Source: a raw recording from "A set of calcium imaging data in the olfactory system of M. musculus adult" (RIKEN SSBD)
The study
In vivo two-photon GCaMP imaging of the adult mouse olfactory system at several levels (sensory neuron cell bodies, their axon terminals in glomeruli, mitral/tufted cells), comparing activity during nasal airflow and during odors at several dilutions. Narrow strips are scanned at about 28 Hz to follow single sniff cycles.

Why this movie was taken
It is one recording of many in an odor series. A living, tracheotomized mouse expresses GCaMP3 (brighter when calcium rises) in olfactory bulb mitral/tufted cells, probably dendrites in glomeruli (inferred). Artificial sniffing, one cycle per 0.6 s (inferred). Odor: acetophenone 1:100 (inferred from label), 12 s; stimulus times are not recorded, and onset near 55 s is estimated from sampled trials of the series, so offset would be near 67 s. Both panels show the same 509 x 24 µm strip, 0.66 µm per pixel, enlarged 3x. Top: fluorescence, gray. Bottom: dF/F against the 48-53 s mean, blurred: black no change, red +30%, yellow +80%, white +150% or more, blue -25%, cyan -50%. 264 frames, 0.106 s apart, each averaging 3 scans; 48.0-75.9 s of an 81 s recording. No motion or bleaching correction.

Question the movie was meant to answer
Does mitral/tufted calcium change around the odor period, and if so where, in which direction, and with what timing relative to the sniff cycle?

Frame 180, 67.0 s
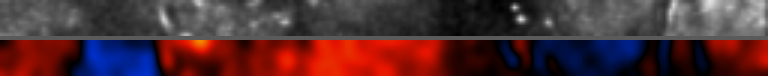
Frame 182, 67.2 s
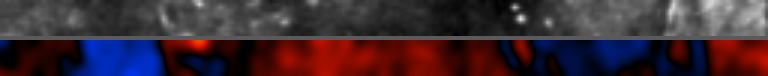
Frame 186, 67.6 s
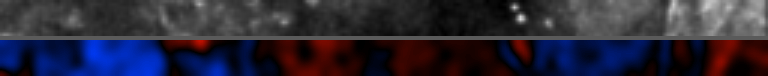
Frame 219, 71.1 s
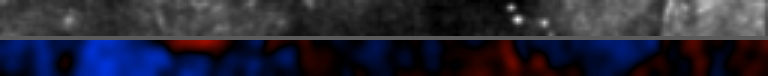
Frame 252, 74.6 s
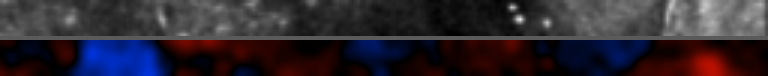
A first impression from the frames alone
A small patch leads its surroundings during odor but trails them by about 0.2 s in air alone. Seen: the patch crests about 0.05 s early over odor sniffs, then about 0.2 s late near the end, with the same 0.6 s period. It also keeps crests of about 15% just after offset, when the surrounding neuropil shows little rhythm. A fixed axon delay or airway delay cannot reverse order. Inference: odor and airflow may reach these dendrites by different routes (chemical transduction versus mechanosensation), or inhibition sets the phase only when drive is weak. The surroundings could be the part that changed phase.

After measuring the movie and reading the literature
Odor leaves one bulb patch near sniff antiphase
After a 12-second odor ends, a small odor-responsive patch of the mouse olfactory bulb follows each sniff almost half a cycle away from its timing before the odor, in 4 of 4 trials of one field, while the neuropil around it shifts by at most about 0.06 of the 0.6 seconds.

What cannot be tested comes first: there is no airflow trace, no sensory-input signal, no blank and no other odor, so the cause is open.

In 4 of 4 trials of one field, a small patch at the upper edge of the strip reverses order with its surroundings after odor. When odor arrives it brightens by 92-147% while the neuropil beneath dims by 6-10%. That it is a clipped glomerulus is inference.

All main regions follow the artificial sniff at 0.600 s during odor. On the same image rows, the patch leads the surround by 0.01-0.06 s before odor and 0.08-0.10 s in odor, and trails by 0.18-0.20 s after it. The 95% interval excludes zero after odor in 4 of 4 trials, before odor in 3 of 4. Against the left region, the patch moved 0.25-0.29 s, nearly half a cycle; the surround moved 0.06 s at most.

The first reader's timing is right; its framing is not. Air alone before odor gives the odor-like order. Chemical versus mechanical routes cannot explain two orders in air. This is an after-effect of odor, present to the end of the film, though weak late in trial 15 (6±2%).

Noise gives 2-3% at most; the patch keeps 6-11%. The reversal precedes the position shift near 70.4 s, and motion regression changes little. Averaging three scans treats both areas alike and row timing is fixed; aliasing of faster body rhythms was not testable.

Two causes are about equal. Adaptation may remove air-driven excitation and leave sniff-locked inhibition. The near-antiphase timing fits, and around offset the phase moves through earlier times. Or residual acetophenone arrives late in each sniff. The patch stays brighter just after offset, and weak late rhythms (0.3-2.3%) also appear in other odor-affected regions, so I withdraw any claim that only the patch inverts. Against residual odor, the strongly driven middle region keeps little rhythm, and patch timing drifts slightly earlier. Against inhibition, trial 15 reverses with its level only 1% above baseline, and inversion follows neither raised level nor odor response across blocks.

The record has no paper text, and the probable source, Iwata et al. 2017, could not be opened. The nearest paper opened, PMC5179112, finds in simulations that periglomerular inhibition shifts mitral phase. Others show timing changes with adaptation and slow recovery after odor; the last argues against lateral inhibition as the cause of suppression. None of the passages I read describes a near half-cycle change after odor, but the most relevant papers were closed to me.

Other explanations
1. Residual odor at low concentration, arriving late in each sniff: about 40%, equal to the favored cause. For: patch level +12 to +40% at 67.2-70.4 s, surround -8 to +3%. Other odor-affected regions also have a late rhythm after odor, but weak: far right 0.32-0.38 s after left in 4 of 4 trials (0.4-2.3%, weakest in trial 15), middle about 0.18-0.36 s (0.3-2.2%; poorly defined in trial 11), the early domain 0.19-0.28 s (0.5-0.6%). A shared late component fits lingering odor. Against: the middle region responds strongly to odor yet keeps only 0.3-2.2%; patch timing later drifts slightly earlier, though thinning odor should come later.
2. Airflow versus chemical route (first reader): about 5%. Against: pre-odor air gives the odor-like order.
3. Changed airflow at valve switching: about 5%. Against: left keeps its phase within about 0.02 s of pre-odor in 67.6-76 s, surround within 0.06 s. Just after offset left is weak and its phase undefined in trial 13.
4. Motion, strip edge, scan timing or averaging: about 3%. Row timing is fixed, and same-row comparison keeps the result. Same averaging applies to both ROIs. Fast heart or breathing rhythms could alias, but a patch-only rhythm locked to the 0.6 s sniff makes this unlikely (inference; raw scans unavailable).
5. Surround changed phase: about 2%; it moves 0.06 s at most, the patch about 0.27 s.
6. Different cells in the patch recovering unequally: about 5%, not testable.

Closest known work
Nearest paper opened: PMC5179112 (passages). Simulations indicate respiration-driven periglomerular inhibition plays a prominent role in phase-shifting mitral activity. Same: inhibition can set sniff phase. Left as new here: a near half-cycle change after odor, lasting to the end of the film, in the passages read not described.
- Iwata et al. 2017 Neuron (no PMC id, not opened): title says airflow-based phase coding of odor identity; coverage of post-offset phase unknown.
- PMC7378796 (passages): sniff-locking of sensory and mitral/tufted calcium. Differs: brain state, not after-odor.
- PMC4672005 (passages): mitral/tufted temporal profiles change with concentration and adaptation. Differs: during odor.
- PMC8059884 (passages): some glomeruli return slowly to baseline after offset in glutamate input; argues against lateral inhibition as the cause of suppression. No phase reversal in the passages read.
- PMC8369031 (passages): preferred mitral/tufted phase shifts with inhalation frequency.
- PMC13116878 (passages): airflow responses in many glomeruli, citing Iwata.
- PMC6397952, PMC8578712 (passages): nothing on post-odor phase in the passages read.
- PMC3761593 (Patterson 2013, odor afterimage): not in the open collection; title only.

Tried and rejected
The position shift near 70.5 s as the cause (reversal precedes it) and sniff-locked motion. Noise (null fits maximum 2.1-3.2%, against 6-11%). Scan-row timing and detrending. Phase change in the surround. Odor-versus-air explanation (pre-odor air keeps the odor order). My own first claim that only this bordered area inverts: withdrawn, since a check finds weak late rhythms in the far right, middle and early domain. A rule that inversion follows raised level or odor response (rho near zero). A first motion script failed on an argument. Raw 28 Hz scans and airflow are unavailable, so absolute delay to inhalation is unknown.

